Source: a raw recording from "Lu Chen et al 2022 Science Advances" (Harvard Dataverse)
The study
The authors recorded barrel cortex activity and behaviour in awake head-fixed mice while the face was stimulated with air, heat or von Frey filaments, with whiskers intact or trimmed off. Their code scores stimuli, whisking and wiping.

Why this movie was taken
It is one of 36 miniscope sessions (six mice, three stimuli, two whisker conditions), allowing comparison across stimuli and whisker states. Here mouse c2h1 (C57, on a wheel, whiskers trimmed off) received innocuous hand-delivered air puffs, up to 1 s each, to the whisker pad every 20-30 s. Puff times were not deposited; the tool or a fingertip may enter the camera view. Neurons in layer 2/3, around the C2 barrel, express synapsin-GCaMP6f (brighter when calcium rises), imaged by one-photon miniscope. Left: smoothed local dF/F with broad background changes subtracted (black = each pixel's 30th percentile, white = +9.3%); vessel outlines can come from motion or blood volume. Top right: raw fluorescence, half size. Bottom right: behaviour camera. The excerpt has 160 frames of 0.2 s (each a mean of four), covering 117-149 s of 11 min. Brain panels are motion-corrected. Camera sync is approximate, sub-second lags are unreliable, and whisk cycles are not resolved. Pixel size is unknown.

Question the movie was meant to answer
In a mouse without whiskers, does barrel cortex calcium change around air puffs or the animal's own movements, and in which parts of the field?

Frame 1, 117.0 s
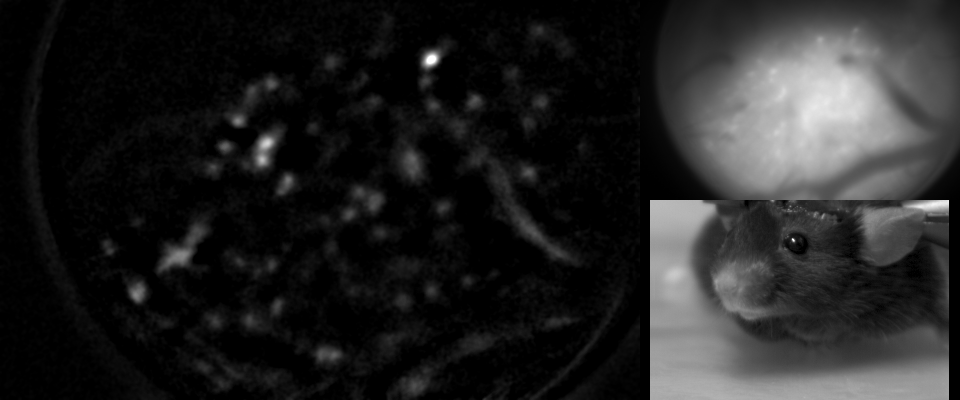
Layer 2/3 neurons of the mouse barrel cortex are being watched through their own calcium: when a cell fires, calcium enters through voltage-gated channels, GCaMP6f binds it and brightens, then fades over several hundred milliseconds, so each spot reports recent spiking rather than single spikes. From other work, these cells receive whisker input from the trigeminal nerve by way of brainstem, thalamus and layer 4, and are also modulated by whisking, locomotion and arousal, while local inhibition keeps their firing sparse. Trimming removes the whisker shafts' leverage but leaves the follicles, fur and skin innervated, so an air puff could still drive the pad's afferents; the experiment asks whether it does, or whether the animal's own movements dominate.

At this moment the network shows sparse, scattered activity: one cell near a vessel is strongly active, a small cluster across the field is moderately so, and dozens of fainter spots are probably weakly active or out-of-focus neurons. The branching surface vessels absorb light and shade the raw fluorescence; the streak along one of them is more likely blood volume or motion than spiking. The mouse has its eye open, with no paw at its face and no puffer visible, so this looks like ongoing activity, although a single frame cannot exclude a recent puff or movement.

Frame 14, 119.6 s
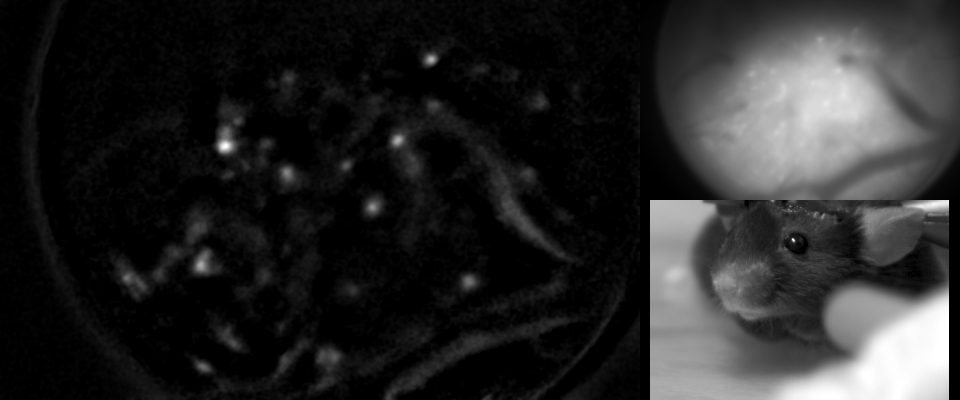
The active ensemble is turning over rather than being recruited as a whole. The strongest cell fades gradually over more than two seconds; because GCaMP6f clears faster than that, it was probably still spiking at a falling rate. The moderately active cluster also dims while a close neighbour brightens. Two cells in other parts of the field peak near 118.8 s and are fading by 119.6 s, and another, near the centre, lights up only around 119.2 s. Many of the faint spots drop out, so fewer cells are active overall.

Meanwhile a hand brings a blunt tool or fingertip up beneath the cheek, first at the edge of view near 117.8 s. The mouse stays still, eye open, without visible flinching or wiping. The approach overlaps the turnover, but no field-wide rise accompanies it, and a puff cannot be seen. Ongoing sparse firing explains this well; sight, sound or anticipation of the hand could contribute. The vessel outlines, clearer along the lower vessel, probably reflect blood volume or slight motion.

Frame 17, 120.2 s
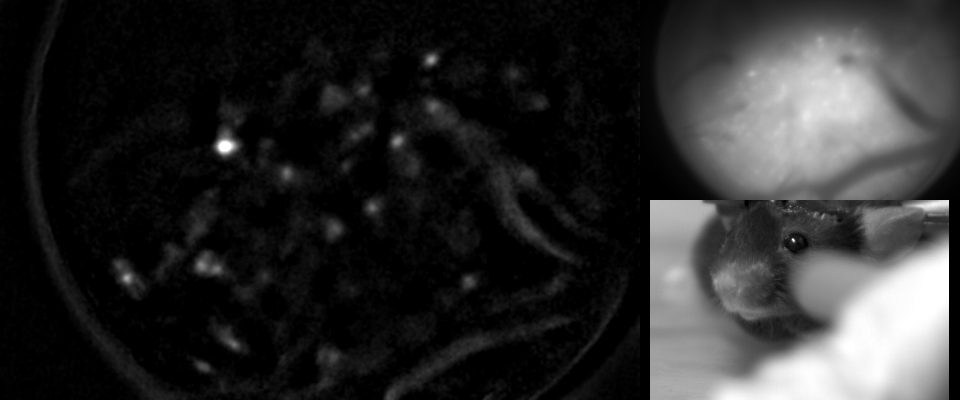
Activity keeps passing between individual neurons, with a modest shift toward a different subset. One cell, already active, climbs to become the brightest by 120.0 s and holds there at 120.2 s, suggesting renewed or faster spiking. From 119.8 s a loose group in the upper-central field brightens weakly, and another cell just left of centre follows at 120.0 s. The central cell that appeared around 119.2 s decays over the same half second, along with several others, as expected when spiking slows and calcium is pumped out while GCaMP6f releases it.

The hand now brings the tip up across the view of the cheek to just below the eye; contact cannot be judged from this angle. The mouse neither blinks nor visibly flinches. The weak recruitment coincides with the approach, so arousal or early air movement over the fur could contribute, but it is patchy and some cells fall meanwhile, so spontaneous turnover remains equally plausible. The sharper, doubled outline along the right-hand vessel probably reflects slight brain motion or vessel-diameter change.

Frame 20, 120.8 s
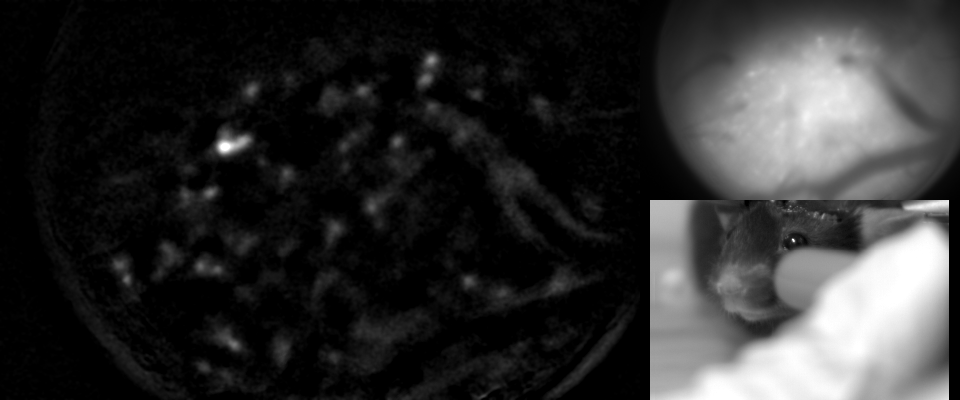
Neighbouring neurons are joining cells that were already active, and several previously active ones decline, so the compact signals broaden in patches. Beside the brightest cell, an adjacent neuron or process brightens by 120.6 s. A second cell appears next to the active one at the upper edge from 120.4 s, and a few between the brightest cell and the lower-left group follow. The central cells and the lower-left pair fade meanwhile, consistent with slower spiking and calcium clearance. Beneath this patchwork, raw fluorescence climbs across the field between 120.2 and 120.8 s, by up to about 7% away from the vessels. The local signal subtracts such shared changes, so a diffuse neuropil response could be starting, although focus or blood volume may contribute.

The tip advances until it points at the whisker pad from just behind it. By 120.8 s the pad fur is rearranged and the trunk starts to swing out behind the head, with the eye still open, so the mouse is beginning to move. Air or touch reaching the skin could cause this, as could alarm at the hand; no airflow is visible. The earliest recruits brighten before the fur changes, though loose camera timing limits that argument. At 120.8 s the vessel outlines and field rim change together, probably from slight brain motion, so new faint signals along the lower vessel are weak evidence of spiking.

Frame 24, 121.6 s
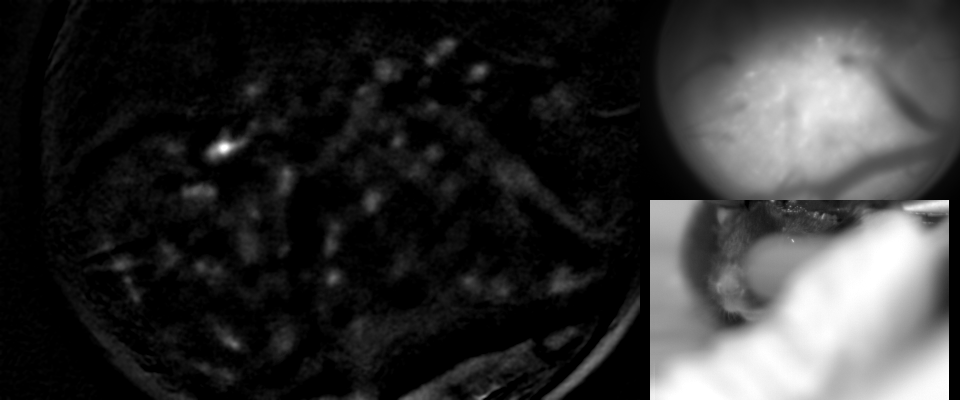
The mouse now blinks and twists its body, while in its cortex only a few neurons stand out above a diffuse, field-wide brightening. At 121.0 s the upper lid is already low over the cornea, at 121.2 s the lids meet in a slit beside the tip, and a corneal glint returns at 121.4 s. The snout and pad fur blur and shift, and the trunk swings out behind the head between 121.0 and 121.4 s. Air or contact driving trigeminal reflexes would explain this, as would a startle at the approaching hand; no airflow is visible.

A central neuron brightens at 121.0 s, peaks near 121.2 s and is fading by 121.6 s, the profile of a short spike burst. A neuron near the upper edge rises alongside it and stays elevated, while the pair beside it dims. The brightest cell persists, so its firing predates the reaction. Raw fluorescence, about 4-9% above its 120.2 s level at 121.2 s, dips again by 121.6 s; diffuse calcium in dendrites and axons could contribute, as could focus or blood volume, and the local signal cannot show it. Skin input or movement-related drive could produce either change, and the timing cannot separate them. New vessel and rim edges at 121.6 s probably mark brain motion accompanying the movement, not recruitment.

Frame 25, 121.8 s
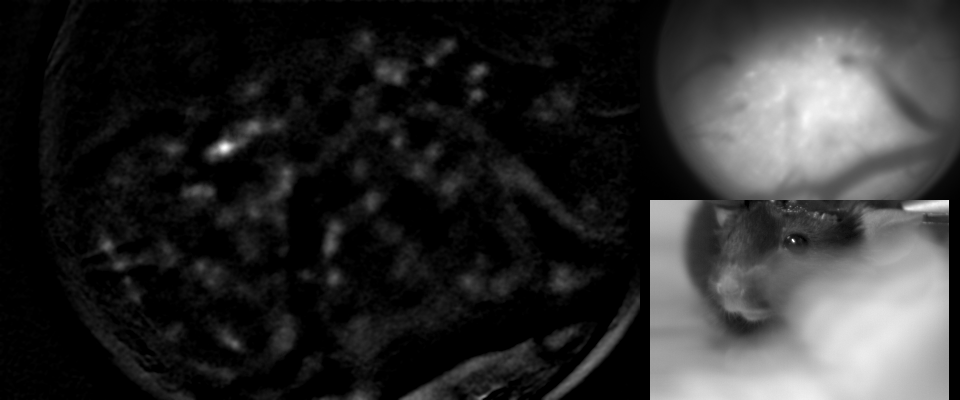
Cortical activity spreads as the hand withdraws, one neuron or small cluster at a time in the local signal and again diffusely in raw fluorescence, which recovers by about 3-4% across the field from its dip. The brightest cell stays active while the adjoining neuron or process brightens again, now as a short string of signal beside it. Near the upper edge, one active group strengthens and a neuron just above it appears; another lights up beneath an already active cell farther along that edge, and a small spot rises at the far vessel-side margin. Meanwhile the central burst cell's neighbourhood shows no matching surge.

The tip has left the face, exposing a fully open eye, so the blink lasted well under a second. The trunk still bulges out behind the head on the side away from the hand, so the posture shift is real and not a shadow of the hand's passage. The late increase could be lingering skin input, touch or air offset, movement, or arousal after the encounter; one frame cannot show whether these rises last.

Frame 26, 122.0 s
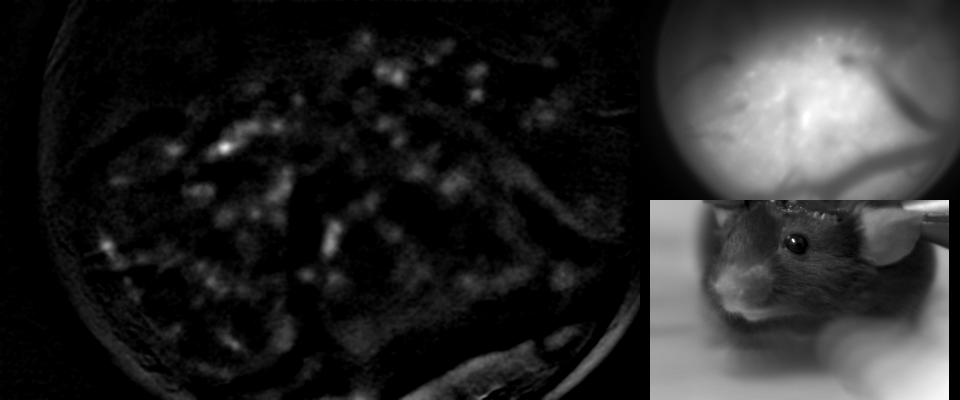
Activity keeps spreading, and the increase noted at 121.8 s now holds in several cells, so it was more than single-frame flicker: about twice as many sites are active as at 120.2 s. The elongated source in the lower centre and the cell near the vessel-side margin brighten, as do part of the upper group and a patch nearer the vessels, which suggests renewed spiking. The long-active cell dims slightly while the string beside it stays lit, so neighbouring cells or processes probably now carry more of that local signal. Raw fluorescence has also risen across the field, by roughly 7-11% since 120.2 s, so a diffuse calcium rise may accompany these cells, hidden by the background subtraction. Vessel and rim outlines are near their strongest, so displacement or blood volume could contribute to the diffuse part more plausibly than to compact cells.

The hand drops away, exposing a fully open eye, the ear and the flank, with no paw at the face. The trunk still shows behind the head and the pad fur lies differently, so the mouse is still moving. Movement or arousal could drive this rise, as could lingering skin input.

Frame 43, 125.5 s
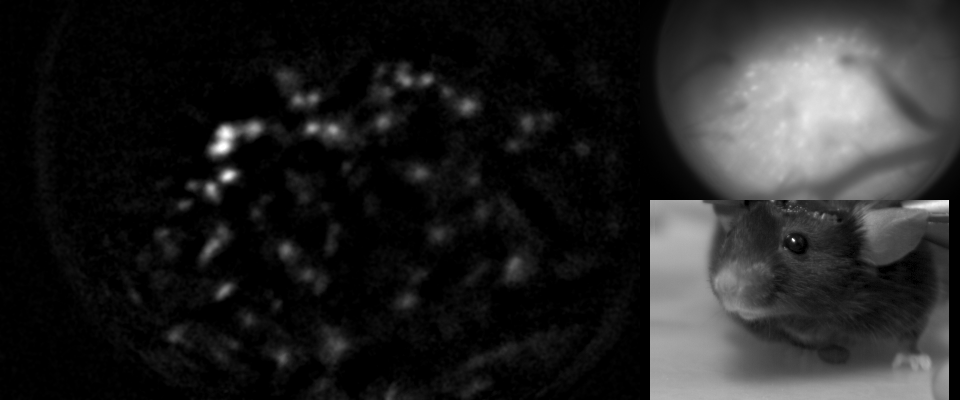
The mouse breaks into a short run and the network answers with broad recruitment, then contracts to a few strongly firing neurons. Between 122.2 and 123.0 s a foot is down, lifted and down again as the trunk shifts, and a dark mark on the wheel slides backward beneath the chin before settling near 123.6 s; the eye stays open and no paw reaches the face. Over the same second neurons join across the left half and upper-central band. Active sites reach about 42 of 170 by 123.4 s, nearly three times the number as the hand approached, then fall to about 26 by 124.2 s. Raw fluorescence stays high until 123.2 s and fades with them. Running is known to raise activity in about a third of layer 2/3 barrel cortex neurons without touch (PMC6565743); delayed touch effects or startle could add to it.

By 123.8 s the long-active cell surges again with its close neighbour, alongside a cell below them and the upper-edge group, while the elongated source fades. It keeps glowing beyond GCaMP6f's usual decay, so it probably spikes on through 124.8 s. The rounded tip slides back into view near the foot at 124.4-125.1 s as the foot and trunk shift slightly, then retreats toward the edge. By 125.5 s fresh cells light up beside the long-active one and along the upper edge. Vessel and rim outlines fade as the strong cells stay bright, so brain motion explains those poorly.

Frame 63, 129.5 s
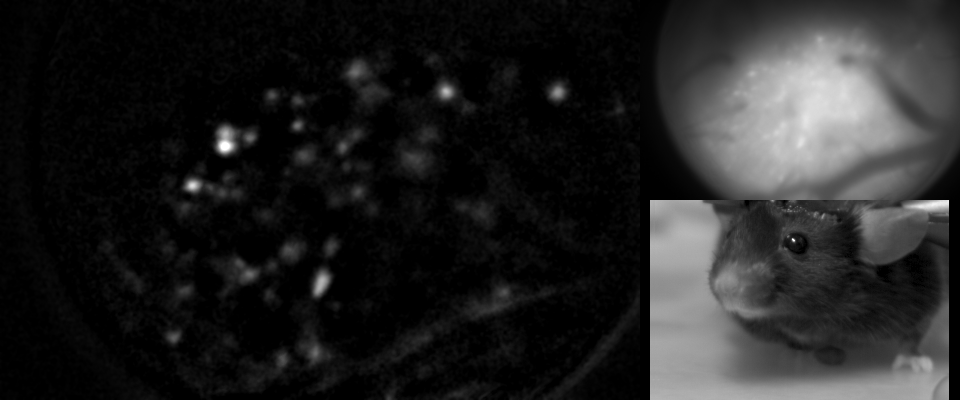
With the hand withdrawn and only the rounded tip resting at the edge of view near the foot, the cortex keeps strong activity going in single neurons and passes it between close neighbours. In the brightest pair, both cells are active at 125.5 s. One then dominates from 126.1 to 128.1 s, the two draw level near 128.9 s, and by 129.5 s the second is brighter. Adjacent cells therefore fire on partly separate schedules, so a signal shared by the whole patch explains them poorly. Two nearby cells rise in succession, near 126.9 and 127.5 s, and fade over one to two seconds. The upper-edge group quiets. From 128.7-129.1 s a left-edge cell just below the pair surges to full brightness, two isolated vessel-side neurons brighten, and the elongated central source follows by 129.5 s.

The mouse stays planted with its eye open, but its pad and snout twitch briefly at 126.9, 128.3 and 128.7 s. The burst of new cells at 128.7-129.1 s follows the last twitches, so brief face movement or the arousal behind it may help trigger such handovers, alongside spontaneous turnover. Vessel and rim edges sharpen together at 126.9 s, with one of the twitches, probably from brain motion.

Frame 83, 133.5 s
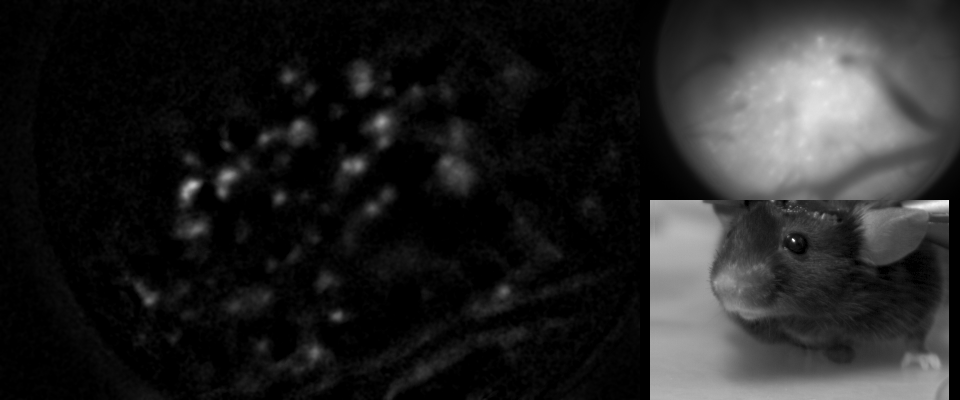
The network first thins to a few strongly active neurons, then abruptly forms a broader, moderately active ensemble just after the mouse moves its whisker pad. The left-edge cell below the earlier pair stays bright until about 132.1 s, too long for one burst to decay, so it probably keeps spiking. The pair and the elongated source fade over two to three seconds, the two vessel-side neurons quiet, and by 132.7 s only about 11 of 170 sites are active, the fewest so far. At 132.5 s the pad and snout shift briefly. Within the next second cells join across the upper-central band and active sites double to about 22 by 133.3 s, though unequally and with much of the lower field quiet. That is roughly the level seen while the hand first approached, well below the recruitment during the run.

The eye stays open, the paws stay down and the tip remains parked at the edge, with no approach. Whisker-muscle activity, a sniff or the arousal behind the movement could favour this recruitment, and spontaneous turnover remains possible. The lower-vessel outlines double at 130.9 s and persist, probably from blood volume or slight motion, which would not easily explain the cells' staggered onsets.

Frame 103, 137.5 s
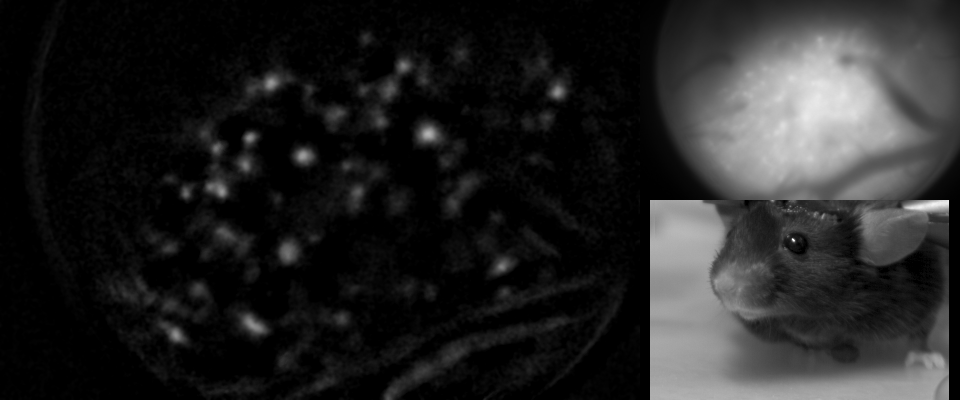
The broad ensemble did not build into a field-wide event: it dims by 134.1 s, then activity concentrates in a few strongly firing neurons and spreads again. An upper-central cell surges by 134.9 s and declines over about two seconds, while a neighbour to its left peaks near 135.5 s and is still bright at 137.5 s, so it probably keeps spiking. A left-side cluster peaks around 135.5-136.1 s. As these fade, another central neuron and one far on the vessel side brighten by 136.9 s, and by 137.5 s several lower-left cells join, reaching territory that was mostly quiet. Local inhibition and shifting recurrent input could produce such handovers.

The mouse keeps its eye open, with no approach, wipe or step; the tip stays parked at the edge. Its pad and snout do shift briefly at 134.1 and 135.5 s, and the first shift is followed within a second by the upper-central surge, so small face movements may again nudge the network, alongside spontaneous activity. The lower vessel's doubled outline merges at the 135.5 s movement and returns by 137.5 s, as expected of reversible brain motion or blood-volume change.

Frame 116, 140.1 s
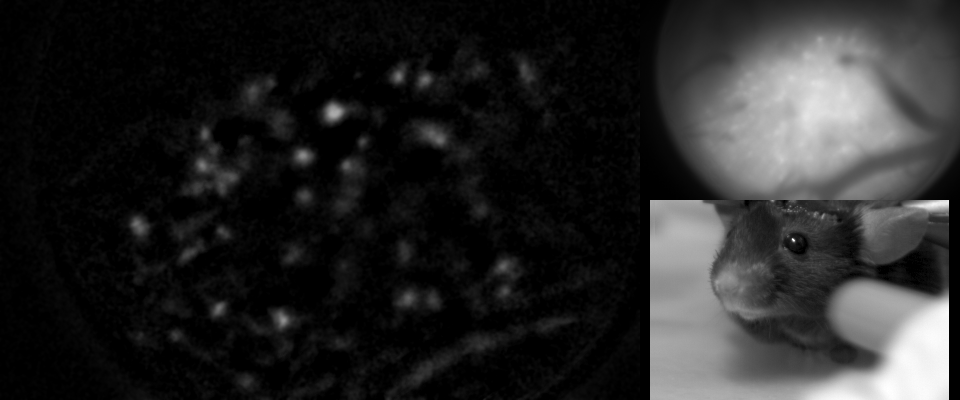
The cortex keeps about 17-24 of 170 sites active while the strongest firing moves to new neurons, before and during the hand's return. An upper-central neuron appears by 137.9 s, peaks near 138.7 s and fades slowly but is still lit at 140.1 s, which suggests continued spiking beyond its initial burst. A lower-left neuron follows by 138.3 s and weakens by 140.1 s, while much of the lower-left group fades. At the upper edge one cell is already bright by 138.3 s and its close neighbour lights up between 138.7 and 139.1 s, as the parked tip just begins to move in from the edge and is still far from the face; air on the pad explains these onsets poorly.

The tip reaches the cheek region by 139.7 s and advances by 140.1 s, without a clear blink or flinch. A far-left neuron emerges and a lower-central pair brightens then, but others decline. Sight or sound of the hand could contribute, yet similar handovers occurred while the tip was parked, making spontaneous turnover at least as likely. The rim and lower-vessel outlines weaken overall, so brain motion explains these separate onsets poorly.

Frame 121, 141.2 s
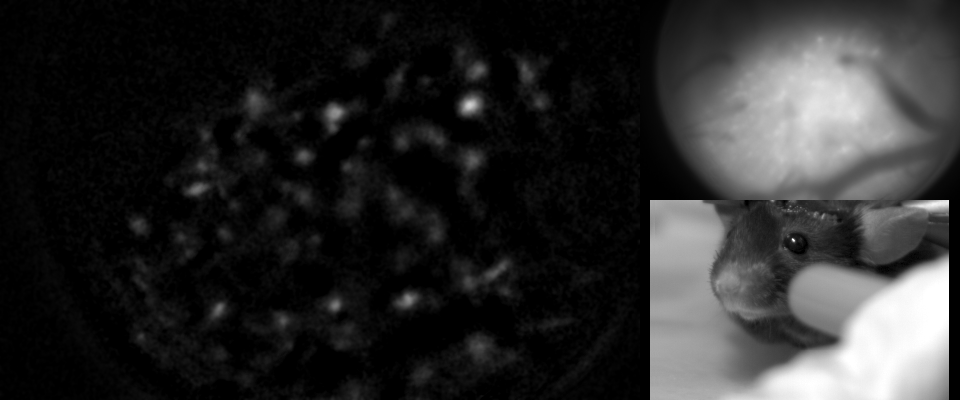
The cortex recruits one neuron strongly as the tip nears the face, while its neighbours follow weakly or fall. A neuron in the upper, vessel-side part of the field emerges by 140.5 s and climbs to become the brightest by 140.9 s. GCaMP6f rises within about a tenth of a second of a spike, so this slower climb suggests a train of spikes. A close neighbour joins by 141.2 s. One cell of the lower-central pair strengthens as its partner fades, a left-side cell flares at 140.5 s and then weakens, and the earlier upper-edge pair and far-left neuron dim.

The tip advances to just behind the pad and nearly stops by 140.9 s, but the eye stays open and the fur shows no clear disturbance. Arousal, unseen air or spontaneous turnover could drive the strong riser; its isolation argues against a broad pad response. The lower-vessel outline fades meanwhile, but a new streak nearby may be a vessel edge rather than spiking.

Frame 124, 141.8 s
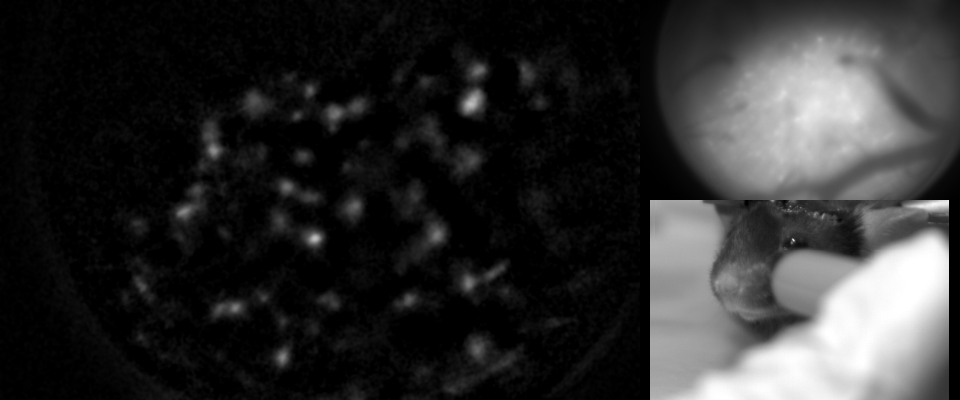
The cortex now recruits a scattered set of central and left-side neurons while the strongly firing upper, vessel-side cell stays active, dimming slightly by 141.8 s. A central neuron emerges weakly at 141.4 s and strengthens through 141.8 s, suggesting continued spiking. One above it and a left-edge cell rise over the same interval and hold, and a lower-left neuron joins from 141.6 s. The lower-central pair weakens meanwhile, so this is again redistribution, though activity now reaches the previously faint centre.

The tip pushes farther forward and up, beside the pad and over the lower eye. By 141.8 s the exposed eye looks narrower and its glint is broken up, which could be a lid starting to close, although the tip hides part of it. Air, touch or arousal could therefore help drive the new cells, but the first risers precede the eye change and no airflow is visible, so spontaneous turnover remains possible. A strengthening streak along the lower vessel probably reflects motion or blood volume.

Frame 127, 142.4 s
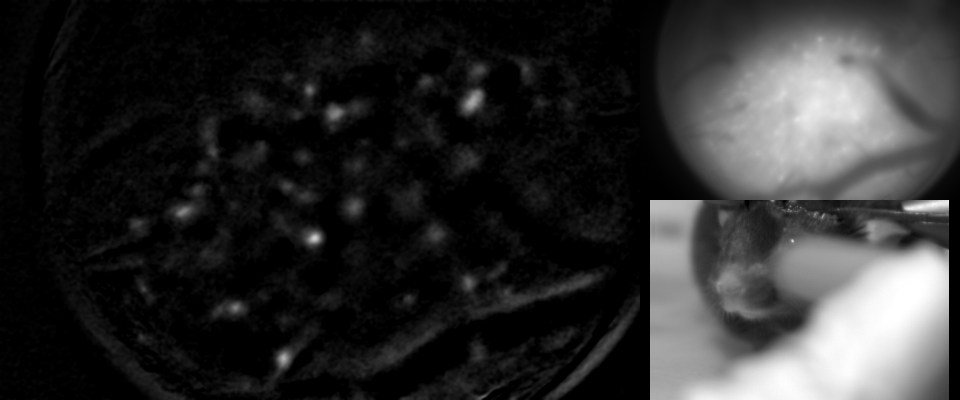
The mouse now clearly blinks and shifts its body, while the cortex shows no matching surge. By 142.0 s the lids have closed to a slit, supporting the lid closure suspected at 141.8 s. They remain shut at 142.2 s, and a corneal glint beside the tip at 142.4 s suggests reopening. The trunk swings into view behind the head from 142.0 s, the same sequence of blink and body twist as in the first encounter. Air or touch could trigger the blink through trigeminal afferents and facial motor neurons, a brainstem circuit (PMC5641296) that need not involve cortex; startle is also possible.

The central neuron, already rising before the blink, stays bright through 142.4 s, and the upper vessel-side cell persists. An upper-central neuron strengthens by 142.4 s, but many left-edge and lower vessel-side cells fade, and active sites slip from about 19 to 14 of 170. Raw fluorescence rises only slightly by 142.4 s, so unlike the first blink this one comes without a marked diffuse brightening, within the loose camera timing. Vessel and rim outlines sharpen from 142.2 s, probably because movement displaces the brain, so some dimming may be optical. Any response to the encounter is therefore sparse so far.

